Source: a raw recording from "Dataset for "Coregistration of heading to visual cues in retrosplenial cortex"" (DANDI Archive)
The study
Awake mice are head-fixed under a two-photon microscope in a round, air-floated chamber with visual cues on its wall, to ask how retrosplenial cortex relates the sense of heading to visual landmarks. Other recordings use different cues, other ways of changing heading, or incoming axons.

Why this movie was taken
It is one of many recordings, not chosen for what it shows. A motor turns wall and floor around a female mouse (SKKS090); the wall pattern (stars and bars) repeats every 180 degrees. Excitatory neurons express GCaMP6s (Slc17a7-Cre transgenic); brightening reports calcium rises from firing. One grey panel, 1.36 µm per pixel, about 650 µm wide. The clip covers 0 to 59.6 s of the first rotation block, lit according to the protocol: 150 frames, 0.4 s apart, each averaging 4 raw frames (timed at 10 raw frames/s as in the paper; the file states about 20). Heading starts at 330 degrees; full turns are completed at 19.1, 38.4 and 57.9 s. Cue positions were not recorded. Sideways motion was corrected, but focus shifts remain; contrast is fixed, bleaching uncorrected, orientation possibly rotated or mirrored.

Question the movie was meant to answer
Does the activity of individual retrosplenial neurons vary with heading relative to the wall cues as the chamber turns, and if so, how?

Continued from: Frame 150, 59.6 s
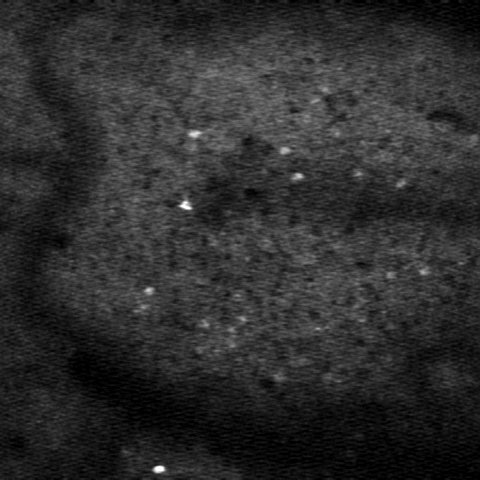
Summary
Retrosplenial cortex is thought to combine visual landmarks with head-direction signals from the anterior thalamus. Here the surroundings turn while the head stays fixed, so the neurons receive changing views without vestibular evidence of turning. Excitatory cells fire sparsely, and GCaMP6s stretches each burst into seconds of brightness: isolated signals here decay with time constants of about 1.5 to 3.6 s.

Seven cells were bright at 0.0 s. As rotation continued, small changing sets took over: a lower cluster at 4.8 s and 13.6 s, then about two dozen cells near 16.8 s, a joint onset of several cells at 23.6 s, a lower-field group near 32 s, and others at 41.6 and 46.0 s. A few cells stayed bright for long periods, such as one right of the upper dark spot from 43.2 s, while a cell beyond the lower vessel rose from 49.2 s and was still bright at 59.6 s. The pattern of background nuclei shows one clear focus excursion, at about 27.6 to 29.2 s, and perhaps a slight one near 47.2 s. Most other shared changes are therefore probably changes in activity, perhaps with arousal.

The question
Partly: the activity of individual neurons changes during rotation, but dependence on heading is not established. Two neurons came closest. The upper-right cell with short processes began firing at 8.8 to 9.2, 29.2 to 29.6 and 47.2 to 47.6 s, about 165 to 200 degrees into every turn, although its second onset overlaps the end of the focus excursion and it stayed bright for very different times. A left-centre cell brightened between about 55 and 95 degrees in all three turns.

Among 95 active sites, 16 repeated across turns better than chance at the 5 percent level, where about 5 were expected. The population as a whole was not more repeatable than after shifting the turns against each other (p about 0.14). If a fifth of the cells had been sharply tuned, simulated responses suggest this would have shown. Only 2 of 95 repeated every half-turn, so view-driven firing, which should repeat every 180 degrees, finds no support here. In rats, some retrosplenial cells do fire in opposite directions in a symmetrical environment [PMC6055052]. Many cells plainly did not repeat: the lower cluster was bright at 18.4 s but nearly lost by 37.2 s, close to the same heading one turn later. Three turns are too few to separate weak tuning from chance.

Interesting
1. Persistent brightness. The upper cell of the right-hand brightest pair is visible throughout, falling to about half from 28.8 to 32 s and again by 59.6 s. Its lower neighbour faded from 10 to 14 s and returned near 28.4 s. The upper cell could fire continuously or have high resting calcium or expression. Persistence is fairly certain, its cause is not. Electrical recording from that cell, or imaging with a calcium-independent reference label, would separate these.

2. Local co-activity. Neighbours in the lower cluster brightened within about 1 s near 13.6 s and were still bright at 18.4 s, while the imaging plane held. They might share input, yet in the second turn two of them fired strongly while the cell with processes stayed weak. I have moderate confidence in the joint firing and low confidence in its cause. Correlations in darkness and during rotation, then paired recordings, could test it.

3. Shared brightening and dimming. Cells and neuropil rose together near 4.0, 15.6, 24.8, 41.6 and 46.0 s and fell together by 10.0, 19.2, 25.6, 34 and 49.2 s. Only the fall at 19.2 s falls at a turn's end, so this is not locked to completing a turn. Arousal or shared inhibition could drive it; brief changes in light are possible for the fastest. Pupil tracking with a structural label would distinguish them.

